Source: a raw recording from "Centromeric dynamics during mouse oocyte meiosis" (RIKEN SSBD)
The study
A collection of confocal time-lapses of mouse oocytes in meiosis, on SUMO, PIAS ligases, Sgo2 and PP2A at centromeres, and on centromeric cohesion.

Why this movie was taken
It is one of several recordings of oocytes expressing mNeonGreen-PIAS1-CENP-C; others in the set express mNeonGreen-CENP-C without PIAS1, presumably for comparison. The fusion was probably designed to bring the SUMO ligase PIAS1 to centromeres through CENP-C, but the record does not say so. Left panel: fluorescence, maximum projection of 10 planes 2.7 µm apart; green is the fusion, magenta is H2B-mCherry (chromosomes). Right panel: transmitted light, middle plane only. 59 frames, about 15 min apart, 0 to 872.7 min; 0.068 µm per pixel, each panel about 30 µm wide. The stage at the first frame is not recorded, and no treatment is stated. Jumps of the whole field are probably the microscope re-centring. Images are smoothed, gamma 0.8, with one fixed contrast per channel; bleaching is uncorrected, so brightness changes need caution. Depth is lost in the projection, and only part of the oocyte is in the field.

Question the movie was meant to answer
In an oocyte expressing this fusion, where is the green signal over time, and how do the chromosomes behave during the recording?

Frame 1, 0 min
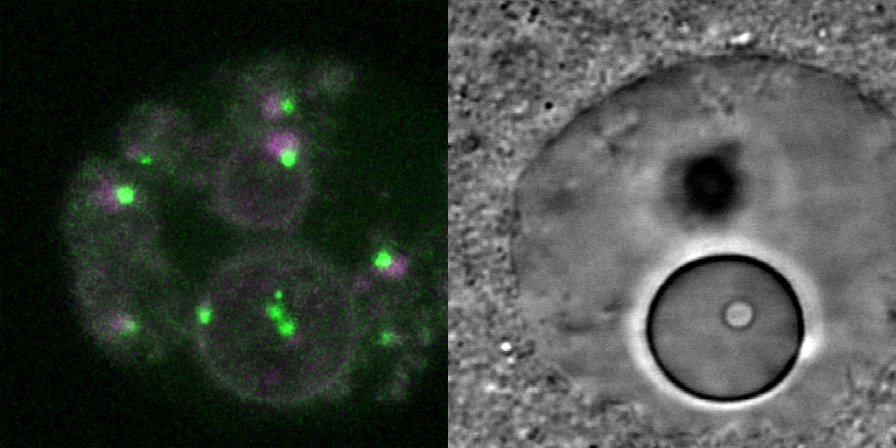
This mouse oocyte is in prophase I arrest: its large nucleus, the germinal vesicle, is intact. In transmitted light the smooth nucleoplasm is bounded from the granular cytoplasm, and a nucleolus about 10 µm across holds a small vacuole; a second, smaller nucleolus lies out of focus.

The oocyte carries 20 bivalents, homologue pairs held by crossovers and cohesin. H2B-mCherry shows their chromatin still decondensed, as faint shells around the nucleoli and diffuse patches toward the nuclear edge, with a few denser clumps that are probably pericentromeric heterochromatin. The PIAS1-CENP-C fusion sits in roughly ten discrete foci, many abutting these clumps. Mouse centromeres lie near chromosome ends and cluster in such chromocentres, so each bright focus probably combines several centromeres. Foci projected over the large nucleolus probably lie on its surface.

When CDK1 is activated, such oocytes normally break down the envelope, condense their bivalents, build a spindle and align them. Separase then cuts arm cohesin, while Sgo2-PP2A protects centromeric cohesin until meiosis II. CENP-C links centromeric chromatin to the kinetochore, so this fusion probably tests whether excess SUMO ligase there disturbs that programme. The fusion is already at centromeres before meiosis resumes; any effect on segregation cannot yet be judged.

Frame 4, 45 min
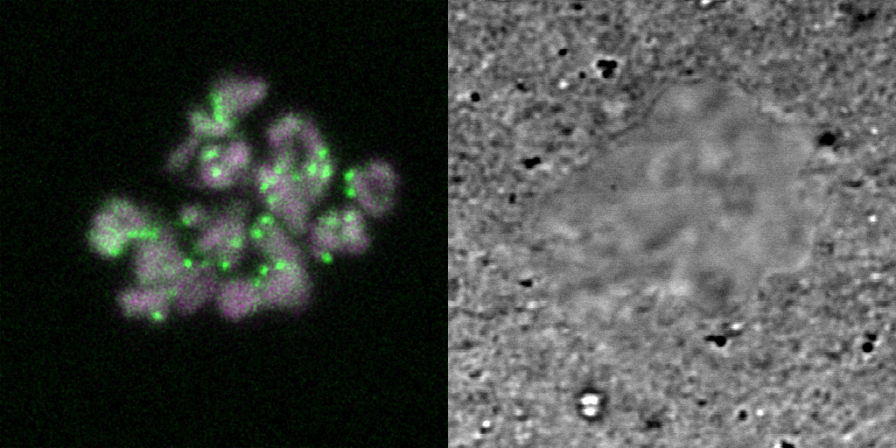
The oocyte has resumed meiosis: its nuclear envelope broke down between 15 and 30 min, presumably because CDK1 activity rose. At 15 min the germinal vesicle still had a sharp border and both nucleoli. By 30 min only an irregular, granule-poor zone remained, with a sphere about 2.5 µm wide that is probably a nucleolar remnant. It is absent from the focal plane at 45 min. The faint nucleoplasmic haze of fusion has also gone, as expected if the soluble pool diluted into the cytoplasm.

The chromatin, spread thinly at 15 min, compacted into thick, crowded bodies by 30 min and into separable bivalents, some ring-like, by 45 min, probably through condensin. The chromocentre clusters broke up alongside: the few large PIAS1-CENP-C foci gave way to some 30 smaller ones, many now single or paired centromeres. This supports the earlier clustering idea. One short row of signal may be centromeres still linked or under tension. Weaker fusion signal also covers the chromosome arms, unless this is bleed-through. The bivalents are not yet aligned.

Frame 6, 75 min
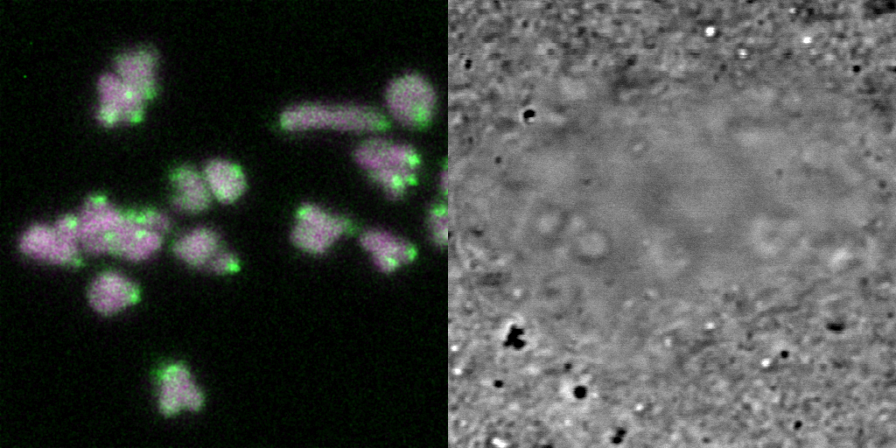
The oocyte has entered prometaphase, and its bivalents are dispersing. They stay within about 20 µm until 60 min, then separate abruptly to span at least 28 µm by 75 min, some leaving the field. This relative movement cannot be a re-centring artefact. The granule-poor zone widens and loses its thin border over the same step. In other mouse oocytes, microtubules growing after envelope breakdown push and carry chromosomes outward before alignment; that probably happens here, but no spindle marker confirms it, and without a control the spread cannot be called abnormal.

The bivalents also become more compact and smooth-edged. PIAS1-CENP-C remains at their ends, with weaker arm signal. One bivalent tapers to a bright focus, suggesting pulling at its centromere. One rod about 7 µm long carries fusion at both ends. It is probably a single bivalent, either already pulled at both centromeres or joined by a distal crossover, which leaves the two homologues end to end without tension; overlap in projection is also possible. Centromeres show no common orientation, and no metaphase plate has formed.

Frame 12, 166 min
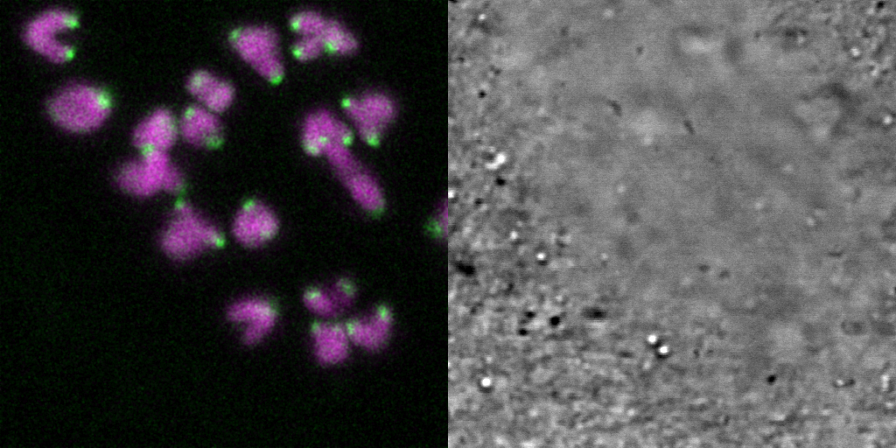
The oocyte remains in prometaphase, but its bivalents now show a shared orientation. At 75 min they were partly crowded and had no common arrangement. From 90 min most are separate, often with two PIAS1-CENP-C foci drawn out at their corners, probably the homologues' centromeres under microtubule pull. By 166 min most centromeres of the outlying bivalents face inward while arms point toward the edge of the granule-poor zone. In other mouse oocytes, bivalents collect this way around a forming spindle, the prometaphase belt; no spindle marker confirms it here. They still span about 28 µm without a plate, which is not by itself a delay this early.

The long rod moves as one unit with fusion at both ends through 135 min, then overlaps a neighbour, so it is one bivalent rather than chance overlap. Its length stays near 7–8 µm while it turns, which fits homologues held end to end by a distal crossover at least as well as progressive stretching.

Arm fusion signal fades relative to H2B-mCherry, which appears stronger, arguing against simple bleed-through. Centromeric foci persist, so the fusion becomes more centromere-restricted, although bleaching may contribute.

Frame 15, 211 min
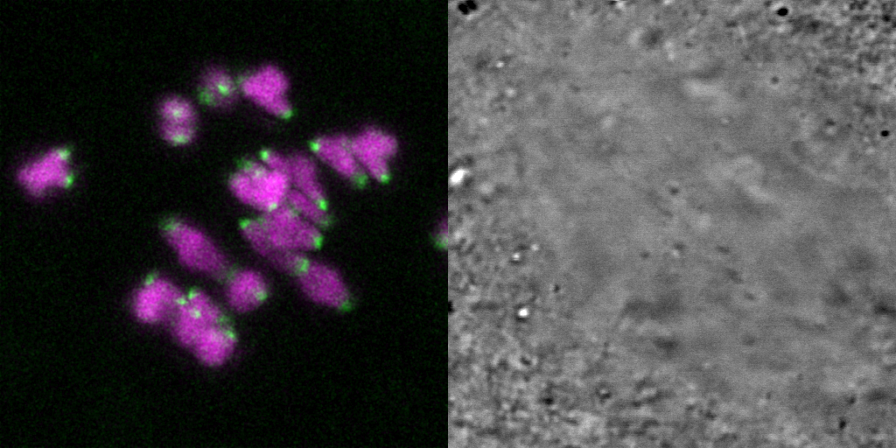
The oocyte is beginning to congress its bivalents, and many are now stretched along a common direction, as expected if the spindle is becoming bipolar. At 166 min the bivalents were scattered, with centromeres mostly facing inward. By 181 min the long rod lies clear of its neighbours, about 6.5 µm long with PIAS1-CENP-C at both ends. By 196 min several others lie parallel to it, and by 211 min most of the visible bivalents have gathered within about 20 µm.

Opposed foci at the ends of these elongated bivalents suggest that homologous kinetochores are pulled toward opposite poles while crossovers and arm cohesin resist. The group runs roughly across this shared axis, so it is probably a loose, forming metaphase plate. Congression is incomplete: one outlying bivalent still has both centromeres facing the group, and another lies at the field's edge.

The fusion remains in distinct centromeric foci. It has not prevented apparent bi-orientation of these bivalents, and no homologues have visibly separated.

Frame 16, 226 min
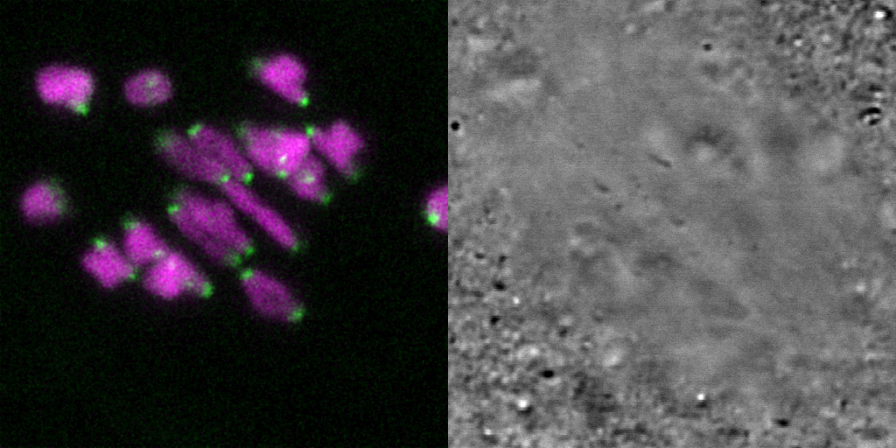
The oocyte is making its meiosis I spindle more clearly bipolar: the central bivalents now lie nearly parallel, where at 211 min many still overlapped or pointed differently. Several carry PIAS1-CENP-C at both ends, including a slender rod about 6.7 µm long and broader neighbours about 5 to 6 µm long. This supports bi-orientation, with homologous kinetochores pulled apart while crossovers and arm cohesin hold. The bivalents form a loose plate about 18 µm long, roughly perpendicular to that pull. A few elongated granules in the granule-poor zone lie along the same axis, perhaps because spindle microtubules order the cytoplasm there.

Congression remains incomplete. About five bivalents lie outside the band, four on one side. Two of these show fusion mainly on the group-facing side, so they are probably not yet bi-oriented. In other mouse oocytes, attachments are corrected over hours, so this is not clearly abnormal. No homologues have visibly separated, and the fusion remains centromeric.

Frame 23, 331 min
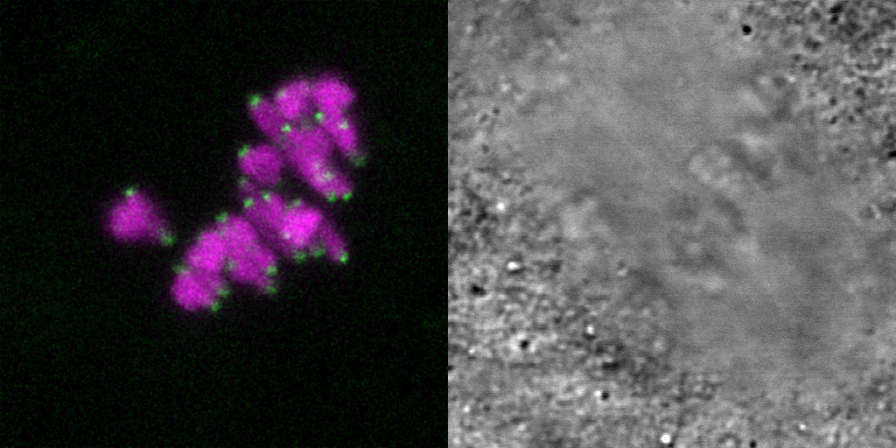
The oocyte now holds most bivalents at a recognisable metaphase I plate, but alignment is not yet stable. Congression was fast at first: by 241 min the bivalents formed a band about 20 µm long, with no outliers in view, although some may have left the field. By 256 min many were strongly stretched along the shared axis, and faint streaks run the same way in the granule-poor zone, supporting a bipolar spindle.

Outliers reappear at that same time point. At 256 min one compact bivalent lies about 4 µm clear of the band, and at 271 min three lie off it, one about 9 µm beyond the band's edge toward a presumed pole, with its visible PIAS1-CENP-C focus facing the plate. None is detached at 301 min, but by 331 min one is in view again, tapering toward the plate, probably because a kinetochore is being pulled. This suggests that attachments are still being corrected.

The plate looks bent and its bivalents less elongated at 331 min, perhaps through tilt or reduced tension. The fusion stays centromeric. No homologues separate about five hours after envelope breakdown, which is not late for mouse oocytes.

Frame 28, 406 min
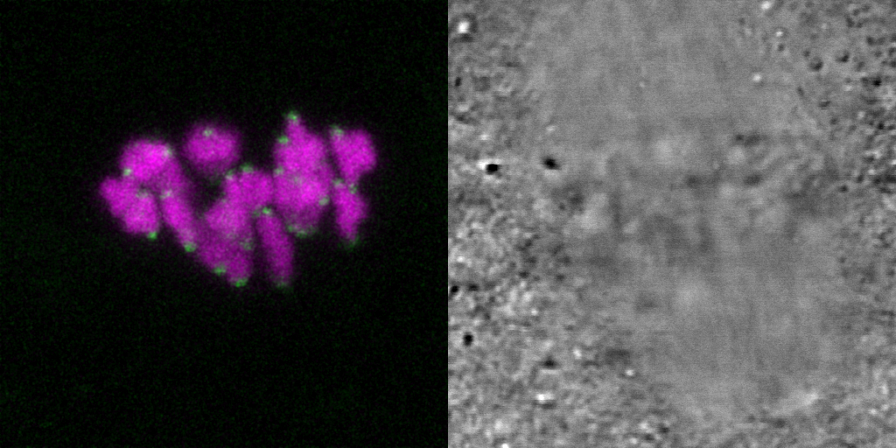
The oocyte still has not settled its metaphase I plate: bivalents loosen from it and regroup, while the spindle axis appears to turn. The outlier drew close to the band by 361 min. At 376 and 391 min, however, gaps opened between bivalents, and several compact ones lay off to one side. By 406 min most had regrouped into a band about 18 µm long and 11 µm deep, with at least one rounded bivalent still beyond its edge. Kinetochore attachments are probably still being released and remade.

Slender bivalents, clear again at 376–406 min, carry PIAS1-CENP-C at opposite ends, so tension persists at least in these. Their axis, the band and the granule-poor zone have turned together by tens of degrees, so either the spindle or the whole oocyte rotated.

No homologues have clearly separated about 6.3 h after envelope breakdown, which is still not late. Incomplete alignment could keep the spindle checkpoint active, but without a control it cannot be attributed to the fusion, which remains in centromeric foci.

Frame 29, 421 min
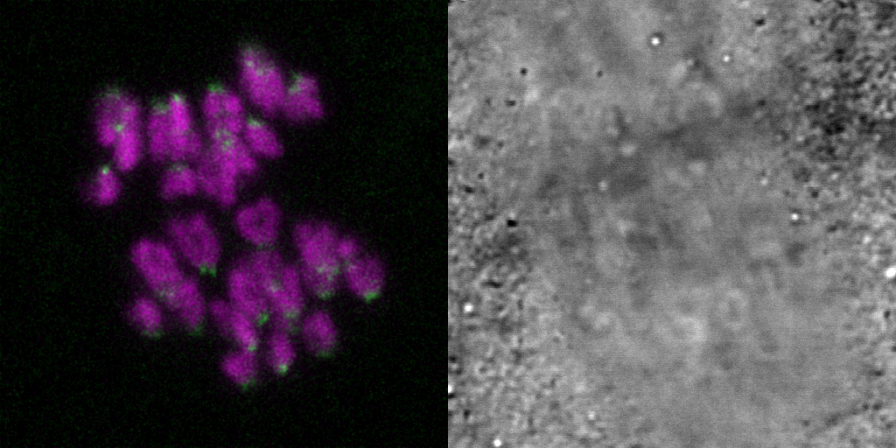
The oocyte has entered anaphase I: within one 15 min interval its single band of bivalents has split into two groups whose centres lie about 11 µm apart. Many chromosomes in both groups carry PIAS1-CENP-C toward the presumed pole, with arms trailing inward, as expected when spindle microtubules pull by kinetochores. APC/C activation has presumably let separase cut arm cohesin, releasing the crossovers that held homologues together.

Some chromosomes look like dyads, sister chromatids still joined. One shows two adjacent foci at its leading tip with its arms behind, suggesting that centromeric cohesin survives, presumably under Sgo2-PP2A. Several smaller bodies could be single chromatids or dyads seen end-on. Both groups are ragged, with a few chromosomes near the midzone, and overlap prevents checking for equal segregation.

The unsettled plate at 406 min therefore did not prevent anaphase, about 6.6 h after envelope breakdown. The fusion remains centromeric and has not blocked homologue separation.

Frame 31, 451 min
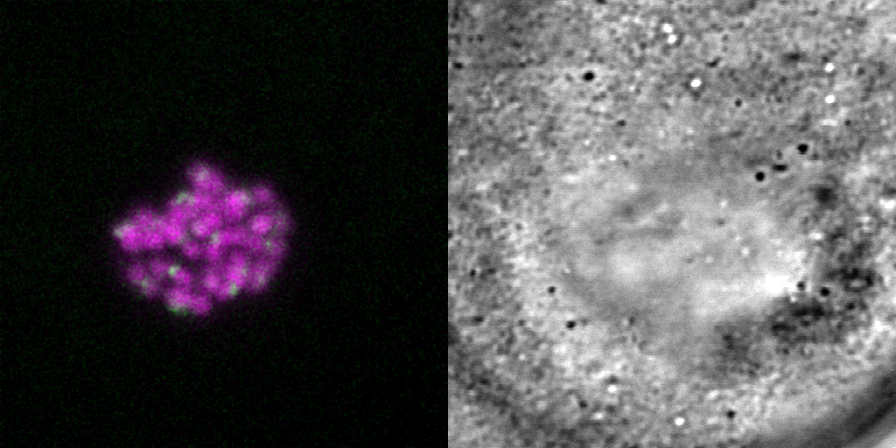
The oocyte has moved through late anaphase I, and the chromosome set still in view is now packing together, as expected at telophase I. By 436 min the two groups lay at least 15 µm apart, up from 11 µm, and many PIAS1-CENP-C foci in the nearer group faced away from its partner, fitting continued poleward pull and spindle elongation. One compact chromosome trailed on the inward side with no clear focus. The partner group was faint and partly outside the field. A curved dark line crosses the cytoplasm between the groups, perhaps the first sign of an ingressing furrow.

By 451 min one cluster, about 12 by 10 µm, remains in a granule-poor zone inside a rounded outline roughly 30 µm across, narrower than a whole mouse oocyte. This may be one end of the cell bulging or being pinched off as cytokinesis proceeds. The cluster's many small rounded bodies are probably mostly dyads seen end-on, still condensed rather than forming a nucleus. The other set has left the imaged volume, and the view shifts in between, so it is uncertain which anaphase set this is; segregation cannot be counted. The fusion persists as small foci among the chromosomes.

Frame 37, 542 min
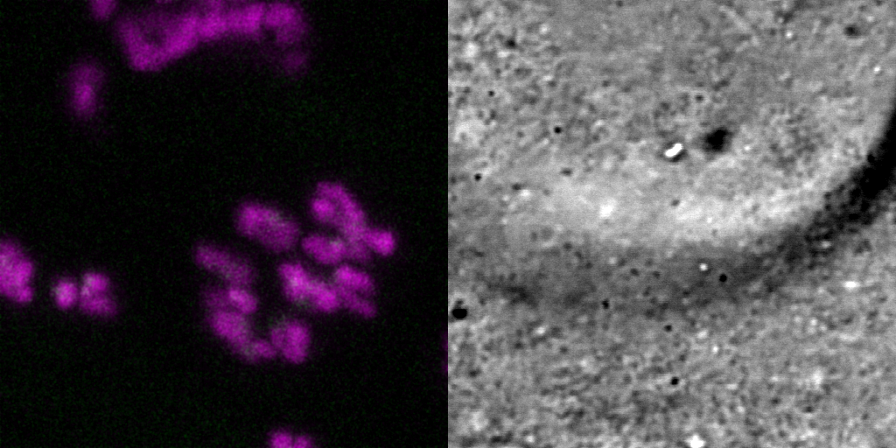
The oocyte has completed anaphase I, and the set that stayed packed in view is now probably in prometaphase II, with no nucleus re-forming between divisions. This set remained about 12 µm wide until 481 min, while another set returned to view from 466 min, in a different direction from the partner seen at 436 min, so the cell or the view had turned. By 497 min the packed set had burst into separate chromosomes over about 20 µm, as the bivalents did at 75 min, so new microtubule forces probably drive it. A hazy H2B-mCherry patch within the ring suggests that some lie out of focus.

A curved boundary sharpens between two granular compartments, indicating cytokinesis. One holds the partner set, mostly still a dense mass, and is probably the first polar body, though it looks large and its full size is unseen. The dispersed chromosomes straddle this boundary in projection, so their own compartment cannot be read directly yet.

Many dispersed chromosomes are two-lobed or V-shaped, with PIAS1-CENP-C near the junction, as in dyads with sisters joined at centromeres. This supports surviving centromeric cohesion, although single chromatids cannot be excluded. They spread to nearly 30 µm by 527 min; by 542 min many regroup within 13 µm, leaving outliers and no clear plate. Fusion foci become faint relative to H2B-mCherry, through loss, dilution or bleaching.

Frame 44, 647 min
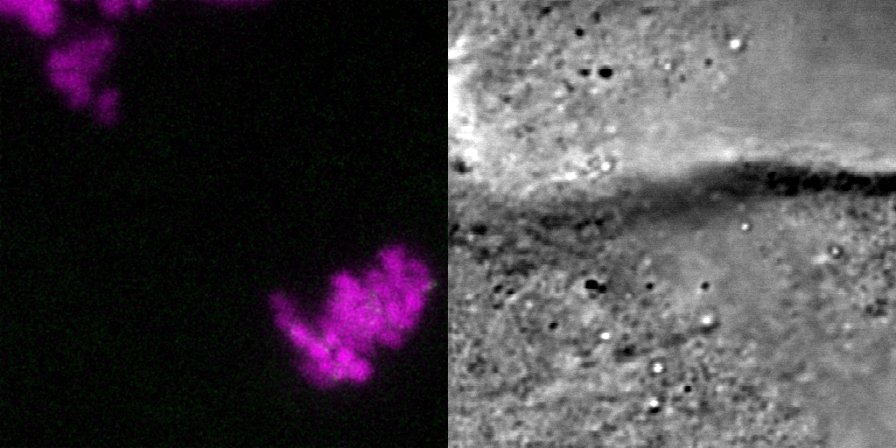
The oocyte has assembled a probable metaphase II plate, much faster and more steadily than its metaphase I plate. Its scattered dyads line up by 557 min and form a band about 11 µm long by 572 min, which then persists to 647 min without separating. Many lie parallel, across the band, with faint PIAS1-CENP-C near their middles, as expected if joined sister centromeres are under opposing pull. A granule-poor zone around the band from about 602 min probably marks the spindle; by then the plate also lies clear of the compartment boundary, on the side away from the partner set. Mouse oocytes normally arrest here, with Emi2 restraining APC/C, but 75 min is too short to establish arrest.

Two or three outliers at 557–572 min stay 5–11 µm clear of the plate and are out of view by 602 min, so their fate and compartment are unknown. The partner set loosens into several clumps by 602 min, so it does not stay a dense mass. Its compartment is about 30 µm or more wide, large for a polar body, with an edge curving on a radius of about 15–17 µm at 572–602 min. Its depth is unseen, so this does not by itself show a nearly equal division.

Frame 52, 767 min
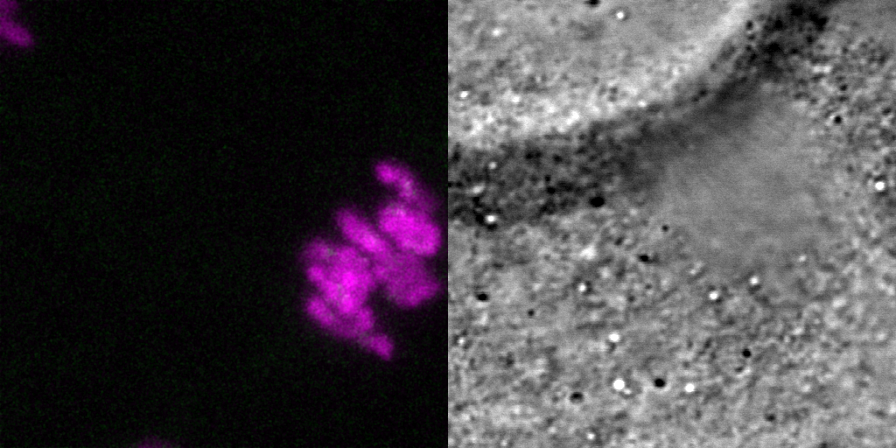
The oocyte is probably holding at metaphase II: its plate has now lasted about 195 min since 572 min without splitting into two sets. This strengthens the case for the normal Emi2-dependent arrest, in which APC/C stays restrained and separase inactive. Most dyads still lie parallel across the band, so their sisters are probably joined and under opposing pull. By 767 min the band is looser, about 13 µm long, with small bodies protruding at both ends; tilt could contribute. A faint H2B-mCherry body enters at the field edge about 13 µm away, on the oocyte side of the boundary, perhaps one of the outliers lost after 572 min.

A granule-poor zone sharpens between plate and boundary, probably spindle. The boundary, nearly straight at 647 min, curves around the partner compartment from 707 min, fitting a rounded but large polar body. PIAS1-CENP-C is now barely above background, so its centromeric occupancy can no longer be judged.

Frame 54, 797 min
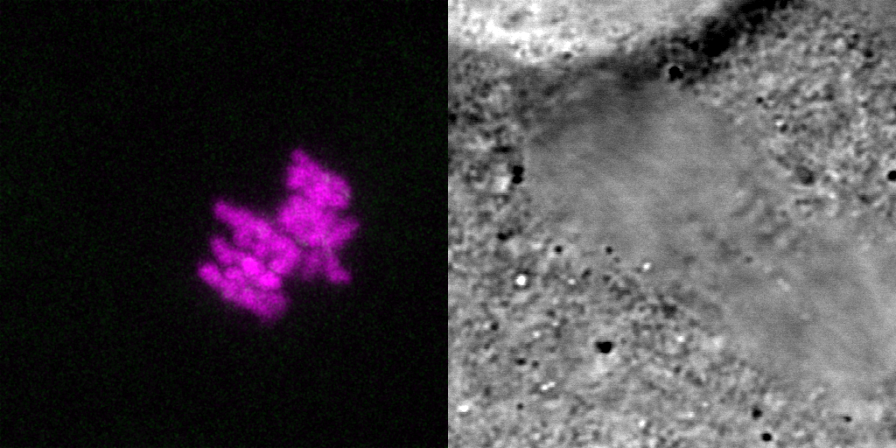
The oocyte is still holding at metaphase II, and its spindle now looks bipolar. The granule-poor zone, previously clear mainly between plate and boundary, extends on both sides of the chromosomes, more than 25 µm along the dyads' shared axis. Part of this gain comes from the field shifting to include the far side. One end lies close to the partner compartment and the zone meets that boundary obliquely, so the spindle is probably angled to the surface there.

The plate stays dynamic. At 782 min its dyads form two blocks with a narrow gap, and a faint V-shaped chromosome lies off the far side, but by 797 min they make one band about 11 µm long again, with a forked body still protruding. The gap runs along the spindle axis, so neighbouring dyads moved apart, rather than sisters toward poles. With about 225 min in metaphase, arrest looks increasingly likely. The faint body at the field edge is gone by 797 min, its fate unknown, and PIAS1-CENP-C foci remain undetectable.

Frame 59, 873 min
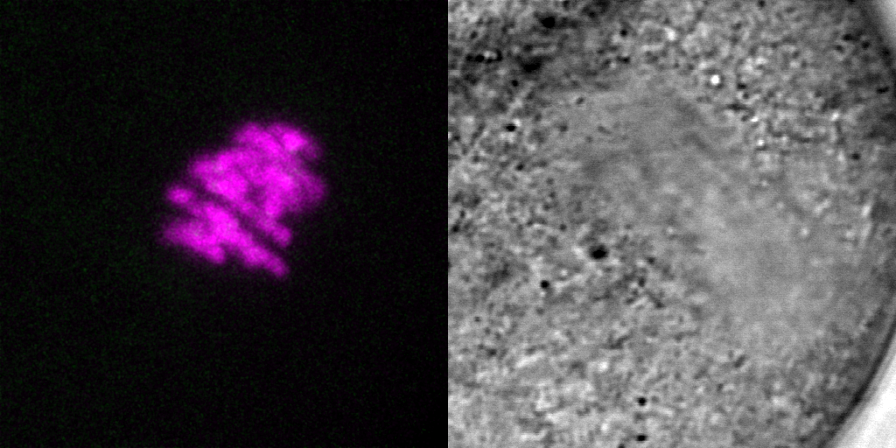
The oocyte is still holding at metaphase II: its plate has now lasted about 300 min without sister sets separating, as expected if Emi2 keeps APC/C restrained. Recording stops here, so release was not tested.

The plate keeps adjusting internally. A curved chromosome end protrudes toward the far pole at 813–828 min, and another projects on the opposite side at 843 min. By 873 min both are drawn in, leaving a band about 11 µm long with dyads mostly parallel to the spindle axis. Such excursions probably reflect dyads shifting under opposing microtubule pull while centromeric cohesion holds; identities cannot be followed through overlap.

The oocyte surface enters view from 858 min, as the field shifts. The granule-poor zone ends within a few micrometres of it, so the spindle probably bridges most of the gap between partner compartment and cortex. The surface curves on a radius near 29 µm, clearly broader than the partner compartment's edge seen earlier, so the first division was probably unequal, even if the polar body is large.

PIAS1-CENP-C was centromeric through meiosis I, but now shows no clear foci. Homologues separated and a metaphase II plate formed, though accurate segregation and any effect of the fusion remain unproven without counts or matched controls.

